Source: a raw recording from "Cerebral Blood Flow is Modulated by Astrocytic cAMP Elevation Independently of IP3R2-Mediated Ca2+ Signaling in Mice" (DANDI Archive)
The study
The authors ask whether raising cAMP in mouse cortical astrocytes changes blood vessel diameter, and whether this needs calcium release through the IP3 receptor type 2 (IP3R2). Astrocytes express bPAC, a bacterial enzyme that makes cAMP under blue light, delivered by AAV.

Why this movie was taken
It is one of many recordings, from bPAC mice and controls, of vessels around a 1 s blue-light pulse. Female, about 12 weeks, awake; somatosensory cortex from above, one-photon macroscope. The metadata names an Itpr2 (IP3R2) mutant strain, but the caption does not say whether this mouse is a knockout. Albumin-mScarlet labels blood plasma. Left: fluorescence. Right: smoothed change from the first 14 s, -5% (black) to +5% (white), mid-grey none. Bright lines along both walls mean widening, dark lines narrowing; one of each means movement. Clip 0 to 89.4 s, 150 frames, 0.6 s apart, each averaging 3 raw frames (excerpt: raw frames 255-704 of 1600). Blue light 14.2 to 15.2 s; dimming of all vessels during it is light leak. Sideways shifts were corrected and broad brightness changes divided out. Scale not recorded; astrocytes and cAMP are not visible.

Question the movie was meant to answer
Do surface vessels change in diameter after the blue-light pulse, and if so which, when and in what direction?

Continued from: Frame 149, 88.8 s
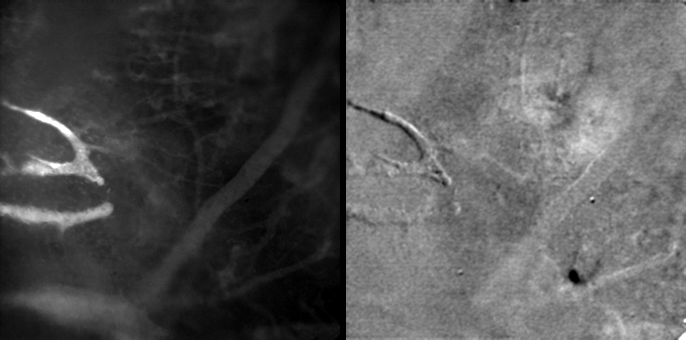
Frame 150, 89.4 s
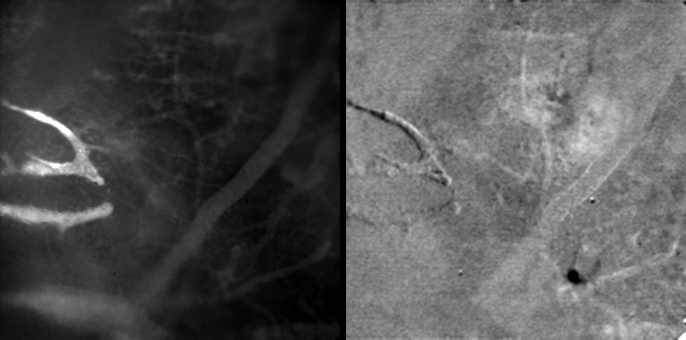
The probable arterial network shows no clear change in the last 0.6 s, about 74 s after the light. The broad vessel's far wall brightens above the junction while its near wall is no brighter, and the measured widening of about 1% is close to its frame-to-frame variation. The thin vessel gains a bright edge on one side and a dark edge on the other, which means displacement more than widening, and the lower branch does not brighten. A new dilation may be starting, but one frame cannot show it.

The excerpt ends with arterial diameter near the middle of its earlier swings, so vasomotion or arousal remains the simplest reading. Across the excerpt, the probable arteries widen and narrow repeatedly without a clear sustained shift after the pulse. A small cAMP effect could still be hidden, and would need repeated trials and controls to detect.

The knot has dimmed to about 30% below its early brightness, so this local plasma loss outlasts a single arterial cycle.

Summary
Pial arteries set flow to the cortex through the tone of their smooth muscle, and labelled plasma outlines their lumens. The broad vessel is probably an artery, since it swings between about 6% below and 10% above its early average within seconds. The thin vessel and lower branch often share its tone, tending to lead it by about half a second. This network was never at rest for long. Before the light it was narrow at 0 s, widest at 6.0 to 6.6 s, narrow again around 10 s and slightly wide at 13.8 s. After the pulse at 14.2 to 15.2 s it narrowed briefly at 16 to 17 s, then widened at 22.2, 27.0, 31.2 to 33.6, 38.4, 41.4 to 42.0, 52.2, 57.0, 67.8 and 78.0 to 80.4 s, with narrowing or a return toward average between; from 43.8 to 51.0 s it was quiet. Most cycles lasted seconds, as expected for vasomotion, which is intermittent in awake cortex (PMC12361817). The two largest dilations, around 6 and 80 s, accompanied movement of the tissue, and body movement is known to dilate cortical arteries (PMC8802326). Single-wall changes are weak evidence of diameter. Plasma in the microvessels and a diffuse patch followed their own time course.

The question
The movie answers this partly. The broad vessel, and less securely the thin vessel and lower branch, do change diameter after the pulse, in both directions. The best-supported events are narrowing of about 5% at 36.6 s and widening of about 5, 7 and 10% at 31.2, 41.4 and 80.4 s, when both walls agree. None is clearly caused by light: similar cycles precede it, the largest later dilation only equals the one before the pulse, and no widening or narrowing is sustained through 89.4 s. No early change stands out either, although in one control recording of the same dataset two vessels widened by about 14 and 22% within 2 s of the pulse; light alone can relax arterial muscle (PMC5290324), and startle could too. A dilation soon after a pulse would therefore not by itself show a cAMP effect. A small or later effect is not excluded. The movie cannot test the need for IP3R2, because the genotype is not stated and bPAC activation is not shown.

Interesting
1. The bright knot beside the lower branch loses about 30% of its fluorescence from 84.6 to 89.4 s while its neighbours stay sharp. It had dimmed by up to 12% around 54 to 63 s and recovered. It may be a branch opening that closes or packs with red cells. The loss is secure, the cause uncertain. Two-photon line scans of diameter and red-cell flow would test it.

2. Microvessels at 8.4 to 9.6 s brighten while a slanting neighbour darkens, recovering by about 10.8 s. A passing plug or uneven red-cell split could reroute flow. I am moderately sure that it is vascular, because the tissue was settling after movement when it began. Fast imaging of labelled red cells, leukocytes and platelets would test this.

3. The diffuse patch brightens from about 7 s, before the light, levels off by about 20 s and persists through arterial cycles, while small dark spots remain near the initial dark patch. Slow change in a deeper bed around penetrating vessels is possible, but I have low confidence because focus drift could mimic it. Volumetric imaging with a stable structural label, with and without light, would separate these.

